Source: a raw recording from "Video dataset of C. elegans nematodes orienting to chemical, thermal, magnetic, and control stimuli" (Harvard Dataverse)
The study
The authors film groups of wild-type C. elegans at the centre of an agar arena in chemical, thermal or magnetic gradients or fields and in controls, and use the animals' centroids to compare their migration strategies.

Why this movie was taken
It is experiment 11 of the no-field control for magnetotaxis, one of many repeated assays; coils cancel the Earth's magnetic field in the arena. Nominally 20-30 day-1 adult N2 worms are placed together at the centre of a 10 cm agar square, in a droplet that must be absorbed before they can crawl away (time not recorded). Single greyscale USB-microscope view, no markers; worms are small bright curves. About the central 36 mm is seen, roughly 56 µm/pixel (inferred). 360 frames, 5 s apart, 0 to 29 min 55 s (inferred from the preprint; no clock). Assays were randomly rotated. Undulations are not resolved; worms merge in clumps and may leave or re-enter the view. A blurred copy of each frame was subtracted and static background dimmed, which also dims worms that stay put and leaves dark halos around clumps. Fixed rings or marks are taken as plate features, reflections or pen marks.

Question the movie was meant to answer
How do the worms move and distribute from the centre over time when the magnetic field is cancelled, and is there any preferred direction?

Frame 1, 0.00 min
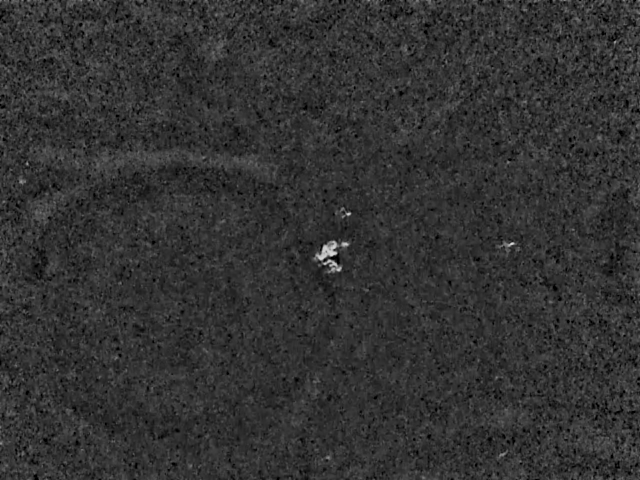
Each worm here is a day-1 adult hermaphrodite about 1 mm long that crawls on its side. Motor neurons alternately contract dorsal and ventral body-wall muscle, and the resulting bends push against the thin water film on the agar. From other work, worms taken off food first search locally with frequent reversals and sharp turns, then make longer runs as the turning rate falls over tens of minutes. Sensory neurons bias those turns and steering; AFD thermosensory neurons have been proposed to detect magnetic fields, though this is disputed. With the Earth's field cancelled, the assay asks how a group spreads without that cue. Roughly even spread would be expected, unless temperature, humidity, odours, the plate or neighbours supply another cue.

Most of the visible animals are still together at the release site, as a tangle roughly 2 mm across in which curved bodies overlap and cannot be counted. The droplet's surface tension is probably still holding them, or they have only just been freed. One or two worms lie just outside the tangle, and another small curved body is already about 10 mm away, so release was probably not synchronous. A fainter mark farther out could be another worm. A single frame gives no direction of travel, and so few outlying animals cannot show a preference.

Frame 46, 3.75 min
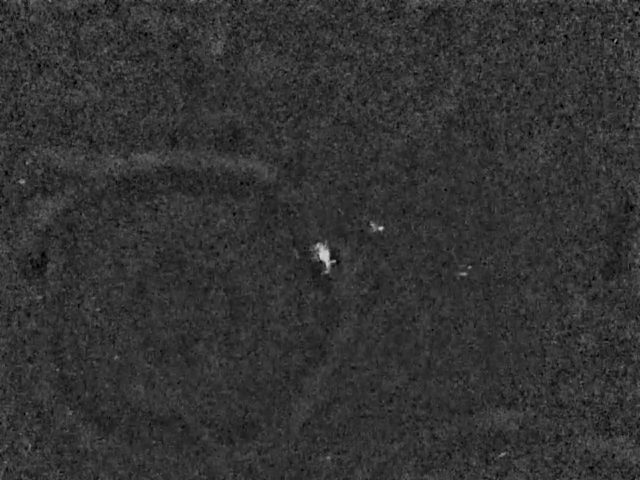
Most of the group is still held at the release site, while the few free animals crawl fast and far. The tangle tightens within the first 40 s, spreads again by 1.5 min, then stays compact. Capillary forces in the shrinking droplet probably pull bodies together while body-wall muscle bends them apart; active social aggregation is less likely because N2 is hypo-social (PMC6522220). Projecting bodies mostly draw back, so many escape attempts probably fail against the film.

One attempt succeeds. A body projects at 2.5 min, appears free beside the clump by 2.75 min and runs to about 7.6 mm at roughly 220 µm/s by 3.33 min. It then turns within about 2 mm for the next 25 s, a switch from running to reorientation. The animal first seen 10 mm out had already run out of view at about 285 µm/s by 0.5 min, and another skirts the lower edge of the view near 2 min. The worm beside the clump, by contrast, lingers about 2 mm away for some three minutes, consistent with local search, and is now about 3.4 mm out. Both visible free worms lie on the same side, but two animals cannot establish a preference. The faint outer mark noted earlier has not moved, so it is probably a plate feature.

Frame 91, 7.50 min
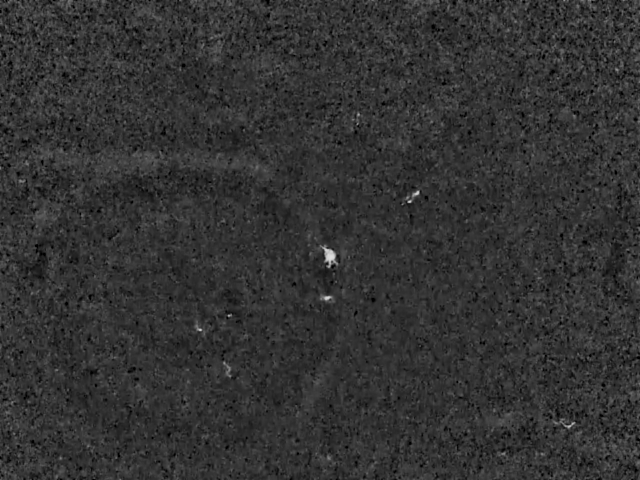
The group is now dispersing, but traffic already runs both ways. The clump opens into separate bodies, briefly divides into about three parts near 6.25 min, then draws together again, as expected if muscle-driven bending works against a residual water film. One body just freed lies about 2.3 mm away.

The worm that lingered beside the clump turns back and merges with it by 4.17 min, while another breaks away from the same side and runs off at roughly 200 µm/s. The animal that had been turning 8 mm out starts a long looping run of about 24 mm at 185 µm/s and leaves the view at 6.50 min. It turned little, which explains how it got so far. A worm also enters the view at the lower right at 7.17 min, moves inward, then turns and is about 16 mm out, so the edge is crossed inward as well as outward.

Two worms left of the site, one of them after about a minute of local search, meet about 6 mm out at 7.0 min and lie together for some 20 s. As they part, a small bright spot remains exactly where they touched. It could be a laid egg or carried debris; eggs are usually retained off food (PMC12002139). Others stay within 6–9 mm, on opposite sides of the site, too few to exclude a bias.

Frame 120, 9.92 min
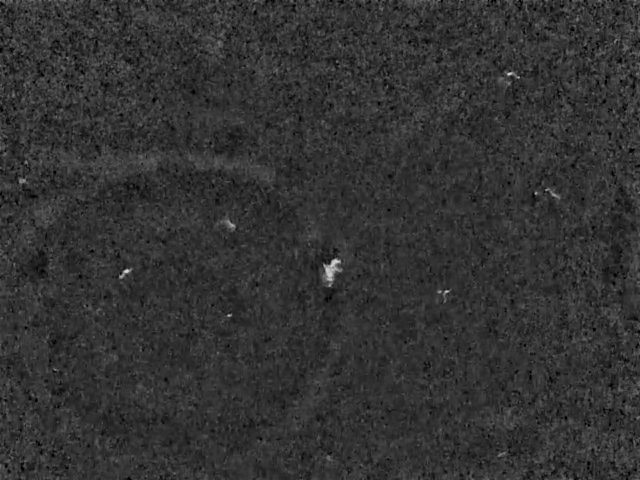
Dispersal continues, but the free animals alternate between runs and reorientation, and some come back instead of streaming outward. One worm lingers about 11 mm out for a minute, then runs on to 15 mm at about 100 µm/s. Another runs to about 13 mm near the lower edge, curves back inward, and is out of view by about 9.5 min. A third enters at the right edge at 8.25 min, crawls in to about 12 mm, then turns outward and around. This fits a biased random walk, in which interneuron-driven turns interrupt forward crawling.

A worm 6 mm out at 7.50 min returns to the release site at about 130 µm/s, swings away once at 2.5 mm and merges with the group at 8.42 min. The body just below the clump rejoins by 7.67 min, and one emerging on the left draws back within about 20 s. Two successful departures follow on opposite sides at about 9.2 min: one runs right at roughly 190 µm/s before turning, and the other reaches 6 mm on the left. The remaining bodies form a loose, forked tangle that still changes shape, so they are active rather than inert.

Five free worms now lie 6–15 mm out on both sides, with no clear preference. The spot left where two worms met has not moved, so it is not an animal.

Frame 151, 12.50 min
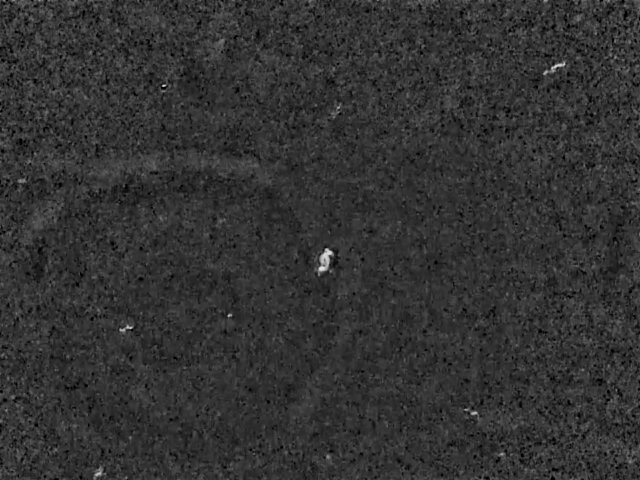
The free worms are now spread around most of the release site, and runs mix with reorientation. Six lie roughly 8–17 mm out in well-separated directions, so no preference is evident, though six is few.

Individual tracks show the turning circuit at work. The worm that had entered from the right loops inward to about 8.5 mm, then runs in a wide arc round the upper side at about 190 µm/s until 11.9 min, and for the next half minute barely advances, consistent with a pause or reversals. The animal that left the clump on the left turns back to within about 4 mm at 10.4 min, reorients, and runs to the far upper left at 150–180 µm/s. Another shuttles within about 3 mm near the far corner. Displacement therefore depends on turning as much as on crawling speed. One animal enters across the lower edge at 11.75 min, so not every outlying worm comes directly from the clump.

The clump became looser, then recoiled into a smaller looped tangle shifted about 0.7 mm. Its bodies are still bending, probably against residual water and each other. The spot 6.5 mm out has stayed fixed since two worms parted there, as an egg or other material left on the agar would.

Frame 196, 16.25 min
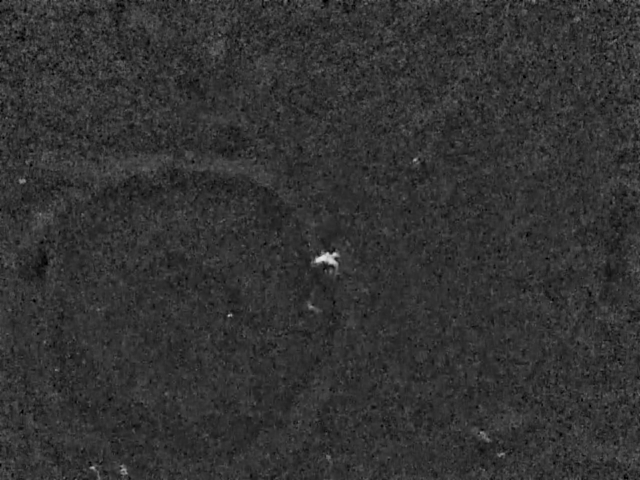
Long-range dispersers are now passing beyond view while others search locally. The upper-left worm keeps running at about 180–200 µm/s, reaches the left edge by about 13.5 min and is gone by 14.5 min. The far-corner worm moves to the right edge, lingers there until about 15.1 min, and is then missing too, so counts here increasingly under-represent the animals that ran farthest.

Another worm shows the run-to-reorientation switch clearly. It moves slowly above the site, runs until about 14.2 min to the far side, then lingers and drifts back inward, ending about 7.5 mm out, slightly closer than it began. Reversals and turns probably cancelled its run. The lower-right worm likewise stays within about 4 mm. At lower left one worm crawls in a wide arc from the left side and is still moving. Beside it, a bright spot with a thin tail appears at about 13.1 min where a worm has been turning at the edge, and then keeps its place and shape; it is either an animal that has stopped or something left behind.

The clump opens into branching bodies by 15.67 min and then draws in, and at 16.1 min a worm slips out below it and is now about 2.8 mm away. Four clearly moving free animals, selectively depleted by exits, cannot establish a preferred direction.

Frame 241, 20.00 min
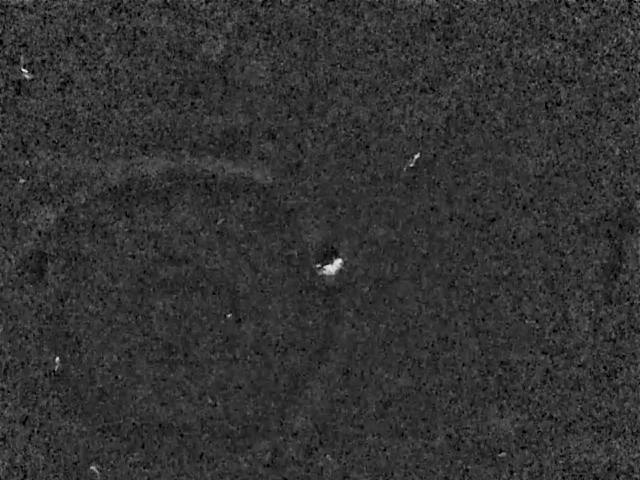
The free worms are still switching between local search and long runs, and the newest escapee does not stay out. The worm that had slipped out below the clump turns back and is no longer separate by 16.6 min, only about half a minute after leaving, so re-joining as well as failed escape keeps the group together.

The clearest local search is in the animal above and right of the release site, which stays within about 1.5 mm of one place, some 7 mm out, for nearly four minutes while its posture changes. Reversals and turns would explain that small displacement, though a pause is possible.

The lower-right worm sweeps past beneath the site at about 160 µm/s, nearest at roughly 9 mm, and leaves across the lower edge near 17.5 min. Another works along that edge, drops from view, and one there at 17.8 min runs inward, then left at about 150 µm/s, slowing to about 30 µm/s near the left side. A third enters from the left edge at 18.25 min, loops inward to about 14 mm, then turns and ends about 20 mm out. The spot with a tail at lower left still has not moved.

The clump stretches and loosens, then contracts by 19.34 min, so some animals remain held or retained but active. Three clear free worms cannot establish a preferred direction.

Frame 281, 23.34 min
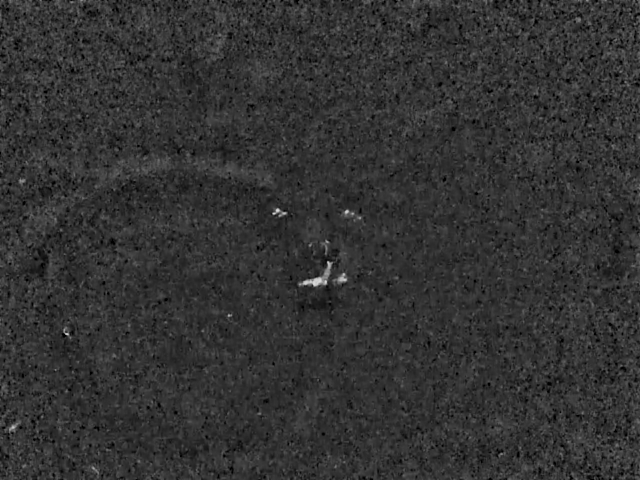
The release-site group is loosening more fully than before: its bodies now bend independently, consistent with a residual water film that no longer holds them tightly. A body appears about 2.5 mm from the clump at 20.59 min, the tangle opens soon after, and by 23.34 min it is a branched group with a separate piece beside it.

Traffic clearly runs inward too. The worm that had been searching above and right of the site sets off at about 20.5 min, curves round, and reaches the group by about 21.25 min at roughly 160–180 µm/s. This animal had been about 7 mm away for minutes, so its return cannot be the droplet's surface tension pulling it in; a cue at the site or an undirected run could bring it back.

Two worms now lie 3–4 mm out. In the last half minute one ran inward from about 5 mm, met another near the site and the two parted, one heading left, so these animals are crossing the margin rather than resting there.

The left-side worm lingers, then from about 22 min crawls toward the lower-left edge at about 85 µm/s, while a second comes up past it at about 150 µm/s. The upper-left worm moves to the edge and is gone after 21.4 min. No free worm is evident on the far right, but so few animals cannot establish a preference.

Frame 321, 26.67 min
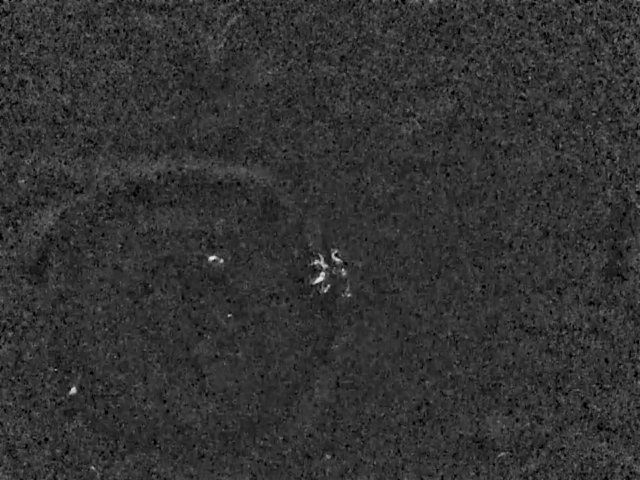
The loosening seen at 23.34 min reversed. The two animals 3–4 mm away move inward and neither is separate by 23.75 min: the left one advances at roughly 200 µm/s between 23.42 and 23.59 min, while the right one is fainter and less certain. By 23.92 min the clump is compact again. Capillary trapping alone therefore cannot explain the group, since crawling animals bring themselves back: residual moisture, traces of food or neighbours' cues might slow or attract them, or their turns might simply lead there.

Body-wall bending then stretches the group by 25.59 min and splits it by 26.09 min. Now several curved bodies lie separated over about 3 mm, its most open state yet. The worm about 6 mm to the left is the one that detached on that side at 26.09 min, having run out at roughly 145 µm/s.

At lower left, a worm crawls toward the edge at about 110 µm/s, and animals dwell there for a minute or more. One enters from the left edge at about 25.8 min and moves inward at about 140 µm/s before slowing; whether it is the same animal cannot be told. Both distant free worms are on the left, too few to show a preference.

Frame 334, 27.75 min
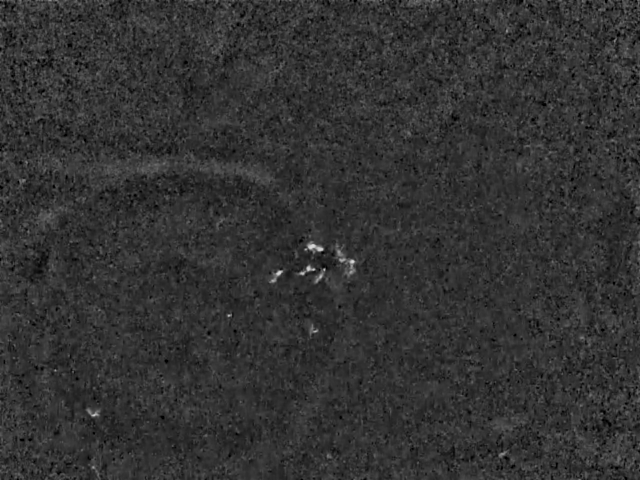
The outlying worm that was 6 mm from the group reoriented and came back, a return that can be followed continuously. It ran outward at about 150–200 µm/s, barely advanced for 10 s around 26.9 min, then headed off in a new direction at about 200 µm/s, which fits a reversal or sharp turn between runs. At 27.42 min it lies about 4 mm from the group, and by 27.59 min it is no longer separate. It may only have touched the margin, because bodies separate again on that side within about 10 s and could include the same animal. Such a brief visit suggests that arriving worms are not firmly captured by residual water.

The group keeps rearranging within seconds and now spans about 4.5 mm, so its bodies are less tightly held. Another worm has slipped out of it in the last 10 s and lies 3.6 mm below.

The lower-left worm dwelled for about 30 s, then moved 1.6 mm in 15 s, a switch from pause or local search to running. Its travel and the return apparently reflect turning decisions, and show no shared heading.

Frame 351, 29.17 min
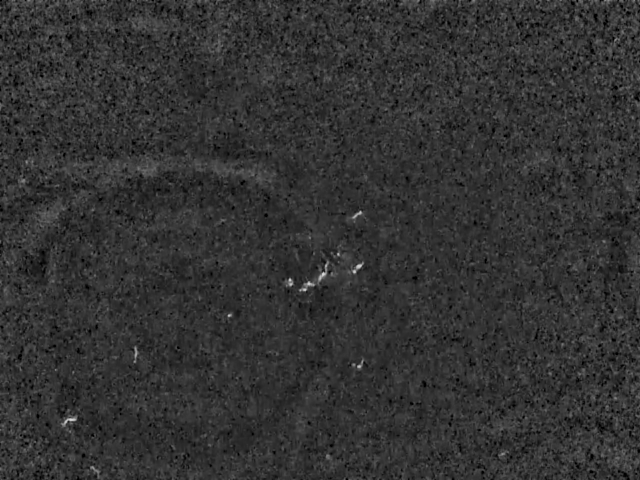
Free worms are now crawling fast, and turning rate largely sets how far each gets. One animal, probably the body that lay below the group, runs toward lower left, covering about 12 mm in the last 55 s at roughly 210–270 µm/s with only gentle bends. Another, probably detached from the group's left side, crawls at about 180–250 µm/s but doubles back and turns repeatedly, ending only a few millimetres from the group. Similar locomotor output thus yields very different dispersal, probably because interneurons trigger reversals and turns more often in one. The lower-left worm runs inward, dwells for about 40 s, then leaves.

At the release site, bodies regroup from a loose ring into a chain, and one lies nearly 3 mm from its nearest neighbour. Such mobility makes strong capillary trapping unlikely now. Runs in the first minutes reached 185–285 µm/s as well, so these animals are not obviously faster than the first ones out. Headings still conflict, showing no shared preference.

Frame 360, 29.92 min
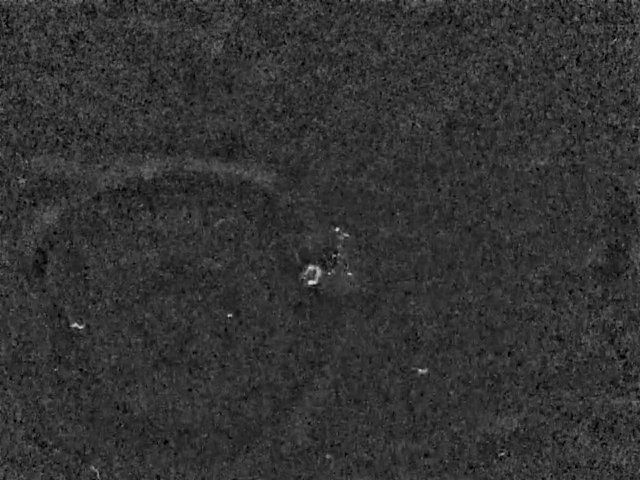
The worms near the release site are still alternating between fast runs and reorientation, and some are drawing together again. The animal that had detached above and to the right lingered until about 29.5 min, then crawled roughly 2 mm inward to the group's margin. One at the group's lower left was no longer separate by 29.67 min and probably rejoined. The scattered bodies gathered on one side and ended as a ring about 1 mm across. A single adult is too short to form it, so two or more probably lie curled end to end, perhaps held together by residual film or drawn by contact or local odours.

Below and to the right, a worm curved at about 200 µm/s, slowed, barely advanced for 10 s, then partly backtracked, consistent with a reversal. The lower-left runner left the view at about 240 µm/s, while another on that side drifted outward at about 100 µm/s. After 30 minutes, dispersal is incomplete and no shared heading is apparent, but unseen exits and uncertain identities prevent a directional test.

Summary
Crawling adults spread by combining runs, driven by waves of body-wall muscle contraction, with reversals and turns, which from other work are set by sensory and interneuron circuits. Release was piecemeal. At 0.00 min most visible animals formed a tangle about 2 mm across, with one body already about 10 mm away that ran out of view within half a minute. The tangle tightened by 0.7 min, then repeatedly opened and drew in, probably as bending worked against residual water. By 9.92 min five worms lay 6–15 mm out on both sides, and by 12.50 min six lay 8–17 mm out. Later counts fell, through exits from view and returns to the group. Free worms mixed long runs with local search; one stayed within 1.5 mm for nearly four minutes before 20.00 min, then went back to the group. Crawling showed no steady trend in speed: runs reached 185–285 µm/s in the first seven minutes and about 220–250 µm/s near the end, so turning, more than speed, set how far each animal got. The group opened most from 26.67 min, yet bodies gathered into a ring at 29.92 min, so dispersal was incomplete. A group also remained at the release site after 30 minutes in the three other no-field controls checked, where few worms were free before about 15 min, later than here.

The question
Partly answered. The movie shows how the worms spread: staggered departures, winding paths, two-way traffic across the edge of view and considerable return to the centre, rather than a uniform outward wave. No consistent preferred direction appears. Outliers began on one side (3.75 min), lay on both sides by 7.50–9.92 min and surrounded most of the site at 12.50 min. Worms left the view on the right, left and lower sides, with the later exits mostly left or below. Distant worms were on the left at 26.67 min, but free worms lay on both sides again at 29.92 min. This is compatible with undirected dispersal without a magnetic cue, but does not demonstrate it: few worms were free at once, some entered or re-entered, identities were lost, and the farthest dispersers left view. Controls alone also cannot show what a field would change.

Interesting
First, worms returned to the group from early on (4.17, 8.42, 16.6, 21.25, 23.75 and 27.59 min), in several cases followed continuously over 4–7 mm. Residual moisture, food traces, ascarosides or contact might retain or attract them, or random turning could bring them back. I am confident of return, but not of its cause. Individually marked worms, washed animals and worm-free droplets or conditioned agar would separate these.

Second, the group loosened and tightened repeatedly, even after its bodies could separate by about 3 mm (29.17 min). Capillarity may dominate early and contact later; N2 is hypo-social and its clusters on food are transient (PMC6522220), so strong social attraction would be unexpected. The reshaping is clear; the mechanism is uncertain. Varying droplet volume and drying, and comparing paralysed worms, would test it.

Third, two fixed spots appeared during the movie where worms had just been: one at 7.2 min where two animals met, and one with a thin tail near the lower edge at 13.1 min. They may be eggs, debris or, for the second, an animal that stopped. Day-1 adults carry eggs, but usually retain them off food (PMC12002139), so egg laying is only a possibility. I am confident that the spots arrived with worms, not of what they are. Higher magnification at those places, or looking for hatched larvae there the next day, would tell.

